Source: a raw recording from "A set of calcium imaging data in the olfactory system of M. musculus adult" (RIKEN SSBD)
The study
In vivo two-photon GCaMP imaging of sensory neuron cell bodies, their axon terminals in olfactory bulb glomeruli, and mitral/tufted (M/T) cells, comparing activity during nasal airflow (natural breathing, artificial sniffing or continuous flow) and during odors at several dilutions.

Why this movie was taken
It is one of many trials; a companion uses periodic airflow, one artificial sniff per 0.6 s. Here airflow is continuous (inferred from a label), though the odor itself may be pulsed. Odor: benzaldehyde 1:1000 (inferred from a label). Cells: olfactory bulb M/T cells, probably dendrites in glomeruli (inferred). GCaMP variant not recorded. Both panels show the same 509 x 24 µm strip, 0.66 µm per pixel. Top, gray: fluorescence. Bottom: dF/F against the mean of 41-46 s, blurred: black no change, red +30%, yellow +80%, white +150% or more, blue -25%, cyan -50%. 188 frames, each the mean of 3 scans, 0.106 s apart, 41.0 to 60.8 s of a 315 s recording. Onset of the first of six presentations, about 48 s, is inferred, not recorded. No motion or bleaching correction; detector offset not subtracted.

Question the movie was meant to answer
Does M/T fluorescence change around odor presentation under continuous airflow and, if so, where, when and in which direction?

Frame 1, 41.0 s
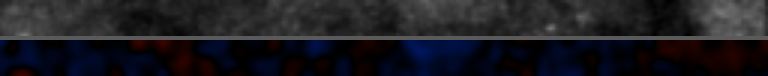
This strip most likely crosses the glomerular layer of the olfactory bulb, where mitral and tufted cells spread their apical dendritic tufts. In each glomerulus, axons of sensory neurons expressing one receptor type release glutamate onto those tufts. Periglomerular and short-axon cells restrain the tufts locally and across glomeruli, and granule cells inhibit M/T lateral dendrites deeper down. An odor can therefore excite some M/T cells while suppressing others. GCaMP follows dendritic calcium, a smoothed proxy for spiking and synaptic drive, and it shows inhibition only where ongoing activity keeps calcium above its floor. Sensory neurons in mouse can also respond to airflow itself, so continuous flow tests what benzaldehyde does without the rhythmic drive of sniffing.

About 7 s before the inferred odor onset, the M/T cells look near rest. Resting GCaMP fills a mottled neuropil, brightest at one end beside a dim gap that may be a vessel or sparsely labelled tissue. Most dF/F departures are weak and patchy. A stretch some 45 µm wide near mid-strip sits modestly below its own baseline mean, and the bright end slightly above. The mid-strip dip is wide enough to be part of one glomerulus between spontaneous bursts, but a single frame cannot separate that from noise or movement.

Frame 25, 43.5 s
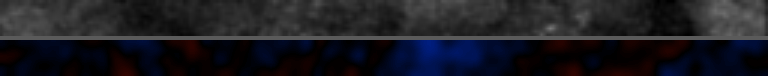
One glomerulus's M/T tufts produce a brief burst of calcium on their own, more than 5 s before the inferred odor onset. The mid-strip patch mostly sits below its mean until 42.3 s, jumps to about +10% on average by 42.5 s, with spots near +15%, then fades through 42.9 s. A weaker flicker follows at 43.2 s, and by 43.5 s the patch is back below the mean. Tufts across about 70 µm brighten together, with a fairly sharp edge and no matching change in neighbours. The landmark bright spots stay put, so a shared glomerular event explains this better than noise or movement.

This supports the earlier reading of gaps between bursts: the dip is probably this glomerulus's quiet level, with bursts lifting its mean, rather than active inhibition. Sister M/T cells can be synchronized by gap junctions, glutamate spillover and external tufted cell bursting; airflow-driven sensory input could also be the trigger. The bright end's slight elevation did not persist and was probably noise.

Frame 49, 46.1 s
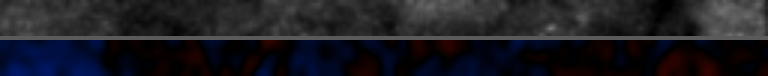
M/T tufts in different glomeruli are fluctuating separately, still before the inferred odor onset. The mid-strip glomerulus dips again near 44.2 s, then bursts twice, to about +11% at 44.9 s and +13% at 45.9 s, the largest pre-odor burst so far, with a return to or below the mean between. Its bursts at 42.5, 43.9, 44.9 and 45.9 s come about a second or more apart. The far end opposite the bright end behaves like a second glomerulus: it is slightly raised at 43.8, 44.3 and 45.2 s, when mid-strip is not, and by 46.1 s sits modestly below its mean across about 70 µm. Both patches end where the resting neuropil changes brightness, which favors real glomerular units over noise, though each swing is small.

Because the two do not rise and fall together, a shared input to the whole strip or whole-field movement is unlikely. Each probably follows its own sensory input and local excitation. Inhibition between glomeruli through short-axon cells could also stagger them, but so few cycles cannot show that. The new far-end dip is probably another lull, not odor suppression.

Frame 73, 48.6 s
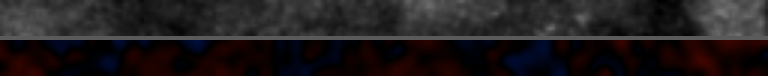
The M/T tufts go on fluctuating glomerulus by glomerulus, and no clear benzaldehyde response has appeared by 48.6 s, about half a second past the inferred onset. The far-end glomerulus leaves its lull by 46.9 s. The mid-strip glomerulus dips across some 60 µm at 46.5 s, returns near its mean at 46.9 s, and dips again weakly at 47.4 and 47.9 s on either side of a small rise near 47.6 s, before recovering by 48.1 s. Lulls that precede the inferred onset fit ongoing bursting with pauses better than odor-driven inhibition.

At 48.6 s, weak patchy elevation of a few percent spans several glomeruli, including mid-strip and the bright end. It could be the first sign of broad sensory excitation, but it is no larger than earlier flicker. The landmarks stay in register, so lateral tissue movement is not an obvious cause. The silence so far is not evidence against a response: odor must still reach the epithelium, activate receptors and drive synapses, and the onset time itself is uncertain.

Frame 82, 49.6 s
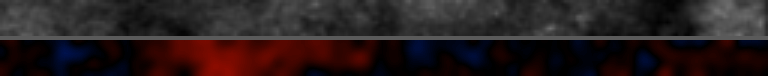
A new group of M/T tufts switches on together at the end of this interval, possibly the first sign of a benzaldehyde response. Tufts between the far-end and mid-strip glomeruli are near their mean at 49.5 s, then reach roughly +10% on average, up to about +15% in patches, over about 150 µm at 49.6 s. That is wide enough for two adjoining glomeruli, and the rise stops near the border of the mid-strip glomerulus, which stays flat or slightly low. Such a fast shared onset fits sensory glutamate release igniting a burst, probably amplified by external tufted cells. However, this is a single time point, no bigger than the mid-strip bursts before odor, so spontaneous bursting or a brief focus shift remain possible.

Before that, the mid-strip glomerulus flickers up at 48.8 s and bursts to about +11% at 49.2 s, with a return near its mean between, and part of the far-end glomerulus rises only at 49.5 s. These look like continuing separate fluctuations. The weak broad elevation at 48.6 s did not build, so it was probably not the start of a response.

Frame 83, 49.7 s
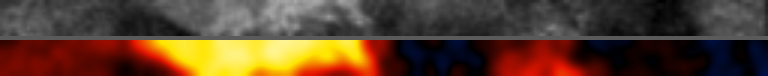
The M/T tufts that began to rise at 49.6 s now fire strongly together, in what is probably the first benzaldehyde response, about 1.7 s after the inferred onset. In about 0.1 s their calcium climbs from roughly +10% to about +80 to +110% across some 140 µm, far beyond any burst before odor. The raw fluorescence brightens within the same sharp borders. Such a steep, shared rise suggests synchronous sensory glutamate release, probably amplified by external tufted cells and coupling among sister M/T cells. A less active notch within the band could mark the border of two glomeruli.

A separate patch about 50 to 60 µm wide, between mid-strip and the bright end, reaches roughly +20 to +30%, and the far end rises weakly. Mid-strip stays at or slightly below its mean, so recruitment is selective; lateral inhibition is possible but unproven. The bright end stays within a few percent of its mean, no more than its usual flicker. Landmarks elsewhere hold still, and neither lateral movement nor a small focus change easily explains a near doubling confined to one band.

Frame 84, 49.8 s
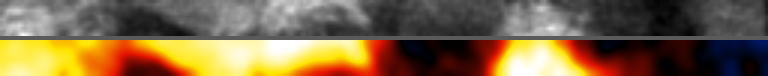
Benzaldehyde now appears to recruit a second and third group of M/T tufts, so the response spreads as separate glomeruli igniting about 0.1 s apart. The far-end tufts jump from a weak rise to roughly +80 to +110% across about 80 µm. The patch between mid-strip and the bright end goes from +20 to +30% to about +150% in its core, and raw fluorescence brightens in both. The first band, already active, climbs further, reaching about +150% in part.

A dim wedge between the far end and the first band stays near its mean, which suggests a border between glomeruli. The stagger probably reflects when each receptor type's sensory input drives its tufts past burst threshold, rather than a wave, because mid-strip, lying between two active groups, stays near its mean. Mid-strip may lack a sensitive receptor or be held down by interneurons; without a clear dip, inhibition remains unproven. The bright end stays within a few percent of its mean, so it shows neither recruitment nor clear suppression.

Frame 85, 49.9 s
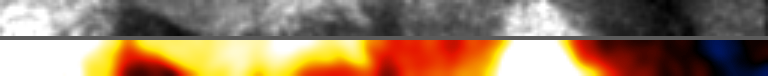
Mid-strip M/T tufts now join the response, about 0.3 s behind the first band. In about 0.1 s their calcium goes from near its mean to roughly +40%, about three times their largest pre-odor burst. The rise is fairly even across about 80 µm and the raw neuropil brightens too, so light spilling from active neighbors is unlikely to explain all of it. This corrects my suggestion that mid-strip might lack a sensitive receptor or be held down: its drive was probably just weaker or later, though brief inhibition that it then escaped is possible, as is excitation relayed from its neighbors.

The far-end tufts and the core between mid-strip and the bright end now reach or exceed +150%, the top of the scale, while the first band changes little and may be nearing a plateau. The bright end still does not join and stays within a few percent of its mean, so there is no sign of suppression there.

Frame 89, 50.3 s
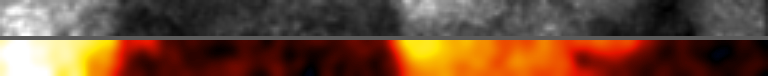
The first band's M/T tufts fall quiet while their neighbors are still near peak. The band, earliest to ignite, tops out near +100% at 49.9 s, is already declining at 50.0 s and drops to near its mean by 50.3 s across its full width, while mid-strip climbs to its peak near +140% at 50.1 s. My earlier reading of mid-strip as weakly driven was wrong: its response is late but strong. A small patch just past the core beside it is later still, reaching about +60 to +70% near 50.2 s.

Opposite changes in neighbors, with the landmarks in place, make one uniform focus shift unlikely. The first band's fast collapse suggests its tufts stopped firing together, with calcium cleared soon after. Feedback from periglomerular and granule cells or falling sensory release could do this; nothing here separates them. The far end stays above +150% until 50.2 s, and its core is still there at 50.3 s, so it outlasts the first band despite igniting later. How long each glomerulus stays active therefore differs. The bright end stays near its mean, without clear excitation or suppression.

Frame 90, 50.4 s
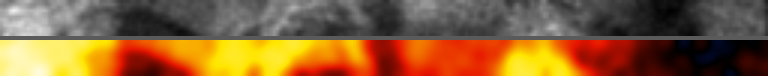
The first band's M/T tufts have reignited, so benzaldehyde appears to evoke repeated bursts there, separated by a pause. In about 0.1 s they return from near their mean to roughly +60% on average and +90% in places over about 110 µm, some 0.8 s after first igniting, and the raw neuropil brightens too. The core between mid-strip and the bright end reignites with them, from about +50 to about +75%, while mid-strip falls from about +65 to about +40%. The far end stays high, slightly reduced.

The two early groups leading again, with mid-strip out of step, suggests a repeated cycle, perhaps paced by pulsed odor, residual breathing-linked input, or burst-and-inhibition loops. The dim wedge beside the far end reappears, supporting a glomerular border. A full collapse and return within 0.4 s is fast for many GCaMPs, so tissue motion has to be considered. But the landmarks stay in place, and these glomeruli showed no shared rhythm before odor, so breathing-linked motion is not the likely source, though a brief depth change cannot be excluded.

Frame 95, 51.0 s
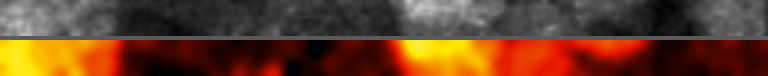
The M/T tufts repeat their firing sequence in a second cycle, which favors a patterned odor response over chance bursts. The first band and the core between mid-strip and the bright end peak together at 50.5 s, the band averaging about +100% and the core reaching the +150% ceiling. As the band starts falling at 50.6 s, mid-strip doubles from about +40 to +75%, and the small patch past the core follows by 50.7 to 50.9 s. This is the same early-then-late order as before, though mid-strip's peak is weaker.

By 51.0 s the band is near its mean, while part of mid-strip holds about +80 to +90%. The far end again outlasts the band, staying near +150% until 50.7 s. The bright end now begins to move as well: from 50.7 s its whole width rises steadily, to nearly +10% by 51.0 s, a much later and slower recruitment than the rest. Fixed delays probably reflect differences in sensory drive or local inhibition between glomeruli. The roughly 0.8 s cycle could come from pulsed odor, breathing or circuit feedback. Landmarks stay in place, so lateral motion contributes little, although small focus shifts remain possible.

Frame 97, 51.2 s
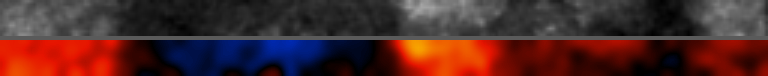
The first band's M/T tufts fall below their own pre-odor level, the first clear undershoot after a benzaldehyde burst. From near its mean at 51.0 s, the band slips just below it in patches at 51.1 s and averages about -6%, reaching nearly -15% in places, across roughly 100 µm or more at 51.2 s, sparing small spots along one edge. The previous pause stopped near the mean, so this silence is deeper. Because calcium can drop only if some activity was sustaining it, these tufts probably had a resting drive that is now removed. Feedback inhibition from periglomerular or granule cells, afterhyperpolarization or falling sensory release could do this; the landmarks hold still, which makes lateral movement an unlikely cause.

Most other responding tufts are shutting down too: the far end drops from about +80 to +30%, and the core from about +35 to +12%. Mid-strip holds near +60% until 51.1 s, then falls to about +40%, again last. The bright end does the opposite: it climbs to about +13% across its width, well beyond its earlier flicker, so its M/T tufts are probably recruited late, just as the band is silenced.

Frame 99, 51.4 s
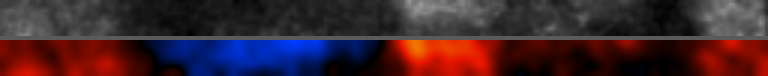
The first band's M/T tufts are being held silent rather than entering a third cycle. Their calcium sinks from about -6 to about -11% on average, and to -20% in the deepest part near the middle of the band, over some 120 to 140 µm. An 0.8 s rhythm predicted reignition near 51.2 s, so my suggested fixed cycle looks weaker: either the interval is lengthening or the bursting has stopped. The steady deepening fits GCaMP decaying after firing ceased, with resting drive still suppressed. Prolonged feedback inhibition, weaker sensory release or lateral inhibition from glomeruli that are still active could each do this.

Mid-strip tufts again outlast the rest of the early responders. They ease from about +40 to +30%, so some firing probably persists there. The far end falls to roughly +15%, and the core between mid-strip and the bright end returns near its mean. The bright end keeps rising instead, to about +17% across its whole width, while the band sinks. These opposite, simultaneous changes make one uniform focus shift unlikely and suggest that benzaldehyde drives the bright end's M/T cells late and weakly, perhaps as they are released from inhibition or receive slower sensory input.

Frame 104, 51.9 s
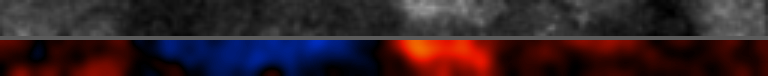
Mid-strip M/T tufts raise their calcium slightly again while the first band stays silent, so the two have uncoupled. Mid-strip eases from about +30 to about +20% by 51.6 s, then returns to +25 to +30% at 51.8 to 51.9 s, and the raw neuropil brightens with it. The rebound is small beside its earlier peaks, but neither the band nor the core joins. Mid-strip therefore probably has its own lingering sensory drive or local bursting; my suggestion of excitation relayed from neighbors now looks weaker, at least for this rise.

The band's suppression bottoms out near -11% from 51.4 to 51.6 s, with patches near -20%, and has eased to about -7% by 51.9 s, about 0.8 s after it began. That brief floor suggests resting drive was largely withheld, by inhibition or weaker input, and is starting to return. The suppression does not deepen as mid-strip recovers, which gives no support to lateral inhibition from mid-strip. The far end fades to about +5%. The bright end's delayed rise also decays, from about +14% at 51.5 s to +5%, over the same period in which the band begins to recover.

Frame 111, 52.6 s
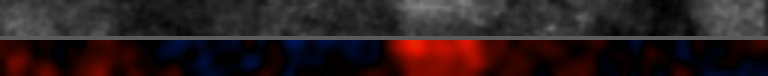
The first band's M/T tufts are being released from suppression and drift back toward resting activity without reigniting. Their calcium eases steadily from about -7% at 51.9 s to -4% at 52.2 s and is within 1 to 2% of its mean by 52.4 to 52.6 s, with only small low patches left. The silence thus lasted a little over a second. This gradual return fits fading feedback inhibition or recovering sensory input letting resting drive resume, with no rebound burst.

Mid-strip tufts remain the only clearly excited group and pulse again: they ease to about +20% at 52.2 s, rise to about +30% at 52.4 to 52.5 s, then slip back to about +20%. This second small rebound, some 0.6 s after the last, suggests renewed local bursting or rhythmic input, though two cycles cannot establish a rhythm. The band recovers while mid-strip rises, further weakening the idea that mid-strip inhibits it. The bright end's late rise is over by 52.3 s, close to when the band recovers. The far end's outer part dips only briefly and weakly before turning slightly positive, and the core stays near its mean.

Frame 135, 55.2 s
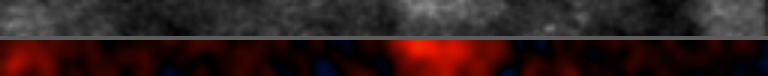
Mid-strip M/T tufts sustain their excitation as a train of pulses, about 7 s after the inferred onset. Their calcium peaks at about +30 to +35% at 53.2, 54.3 and 55.0 s, with easings to about +20% near 53.5 s and +13% near 54.6 s, and is back near +20% by 55.2 s. Because it repeatedly rises again instead of only fading, slow GCaMP decay cannot explain it; these tufts are probably still firing on lingering sensory release or local excitatory loops. A small part facing the first band repeatedly reaches about +50 to +60%, perhaps a more strongly driven subset of dendrites.

Mid-strip is no longer quite alone. From about 52.7 s the far end's outer tufts, over some 40 µm, settle into a weak but lasting rise of about +7 to +15%, while its inner part stays nearer +5%, so a second, milder persistent drive has probably appeared there. The first band reaches its mean by about 52.8 s, roughly 1.7 s after its dip began, and then sits a few percent above it, without a rebound burst. It recovers beside a still-active mid-strip, again giving no sign of lateral inhibition. A weak shared rise at 54.6 to 54.8 s, which includes the bright end, largely fades by 55.2 s except at the far end and shows no renewed burst.

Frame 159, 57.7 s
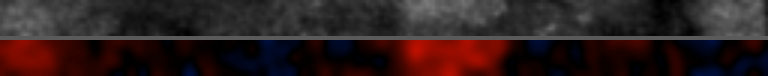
Mid-strip M/T tufts are shifting from sustained excitation to separate bursts with deeper pauses. Their calcium sinks to about +12% at 55.3 s, peaks near +30% at 55.6 s, higher on the side facing the first band, and falls to roughly +10% across the glomerulus by 55.9 s. It recovers to about +20% from 56.1 to 56.6 s, sinks to about +6% at 57.3 s, then returns to about +18% by 57.7 s. That near-baseline trough, the deepest since this glomerulus joined the response, suggests that lingering sensory or local excitatory drive is weakening and no longer bridges the gaps between bursts. Stronger inhibition could also deepen the pauses.

The far end's outer tufts stay weakly raised, about +10 to +15% and briefly near +20%, over some 40 µm. They hold steady while mid-strip dips at 57.3 s, which argues against a uniform focus shift and favors separate glomerular drive. The first band and core hover near their means, with no renewed response.

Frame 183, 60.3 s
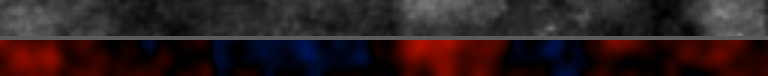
Mid-strip M/T tufts now fire in separate bursts with pauses that nearly reach rest, about 10 to 12 s after the inferred onset. Their calcium peaks near +25% at 58.2 s, highest on the side facing the first band, again near +25% at 59.2 s, and near +30% at 60.0 s, with the raw neuropil brightening each time. Between bursts it falls to about +6 to +10% from 58.5 to 59.0 s and to about +3% at 59.6 s, and it has eased to about +13% by 60.3 s. Bursts this discrete, roughly a second apart, resemble the spontaneous pattern before odor, but they are about twice as large. The drive is therefore not simply fading: inputs probably still push these tufts past burst threshold intermittently, through lingering sensory release or intrinsic bursting. The pauses show that recovery toward the resting state is well under way, although baseline drift could contribute.

The far end's outer tufts stay weakly raised, around +10 to +15%. The first band dips slightly at 60.3 s, within its usual flicker, so there is no sign of renewed suppression.

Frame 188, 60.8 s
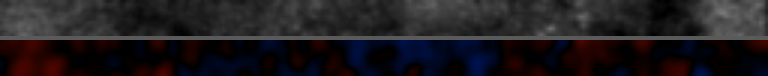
Mid-strip M/T tufts fall silent enough to dip just below their own pre-odor mean, for the first time since they joined the response about 11 s ago. Their calcium declines from roughly +13% at 60.3 s to the mean by 60.7 s and a weak, patchy -3% or so at 60.8 s. This gradual fall fits GCaMP decay after a burst ended. Similar lulls occurred before odor, so the excess drive has probably largely faded. One lull cannot prove this, and inhibition or a small focus shift could contribute. The first band stays within its flicker, and the far end is still only weakly raised.

Overall, the M/T tufts changed after the inferred onset despite continuous airflow: several glomeruli burst strongly at staggered times, the first band was then suppressed for over a second while the bright end rose late and weakly, and mid-strip stayed excited longest, with a fainter lasting rise at the far end. One trial cannot prove benzaldehyde caused this or separate sensory timing from local inhibition.

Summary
In each olfactory bulb glomerulus, sensory axons expressing one receptor type excite M/T tufts, while local interneurons restrain them. GCaMP reports the resulting dendritic calcium. Before the inferred odor onset (about 48 s), glomeruli fluctuated separately; mid-strip burst repeatedly, to about +10 to +13% at 42.5, 44.9 and 45.9 s. At 49.6 to 49.7 s a first band of tufts ignited to about +80 to +110%. The far end and a core beyond mid-strip followed at 49.8 s, then mid-strip at 49.9 s. The band collapsed by 50.3 s, reignited at 50.4 s in a second cycle with a similar order, and fell below its pre-odor mean from 51.1 s, to about -11% on average and -20% in places. It returned gradually, reaching its mean near 52.5 to 52.8 s. The bright end rose late, from 50.7 s, to about +17% at 51.4 s, and was back by 52.3 s. Mid-strip stayed excited, pulsing to +25 to +35% until about 60 s with ever deeper pauses, and dipped below its mean only at 60.7 to 60.8 s. The far end's outer tufts kept a faint +10% or so from 52.7 s almost to the end. Feedback inhibition, falling sensory release and lingering input could explain these differences, but calcium alone cannot separate them.

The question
Yes for the change itself, with its cause unproven. M/T fluorescence rose strongly in several glomeruli between 49.7 and 51.0 s (frames 49.7 and 50.4 s), far beyond earlier flicker (41.0 s). It then fell modestly below baseline in the first band, from 51.1 to about 52.4 s (frame 51.4 s), while mid-strip stayed raised and the bright end rose weakly and briefly. By 60.8 s most tufts were near baseline. The same strip under periodic airflow showed a similar order, band suppression and late bright-end rise, so the pattern is unlikely to be chance. Landmarks moved by less than about 1 µm along the strip, so lateral motion explains little, though depth changes remain possible. Benzaldehyde as the cause remains unproven: onset and airflow condition are inferred, and there is no blank.

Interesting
1. The first band led mid-strip by about 0.3 s, and again by about 0.2 s in the second cycle; the band, core and far end also led mid-strip in the periodic-airflow trial. Latency could carry odor information, reflecting receptor sensitivity or local inhibition. Fairly sure of the order, unsure of its cause. Test: repeat trials across dilutions while imaging sensory terminals in the same glomeruli.

2. Two bursts about 0.8 s apart appeared despite the inferred continuous flow. Under periodic airflow the band, far end and bright end pulsed every 0.6 s before odor; here they showed no such rhythm, which makes residual breathing input or breathing-linked motion less likely pacemakers. Pulsed odor or circuit feedback could pace the bursts instead. Sure of the two cycles, unsure of a rhythm. Test: record respiration and odor concentration, and image a calcium-insensitive reference fluorophore.

3. The band was suppressed for just over a second while the bright end rose and fell over nearly the same time, and mid-strip kept pulsing for about 9 s. Neighboring glomeruli therefore follow one odor with opposite signs and very different durations, with no support for inhibition from mid-strip. In other work, strong lateral inhibition of M/T cells comes from only a few scattered glomeruli (PMC6367436), so a specific link between the two is conceivable but only a guess. Fairly sure of the divergence, unsure of the mechanism. Test: image sensory terminals, block GABA receptors locally, or silence short-axon cells.

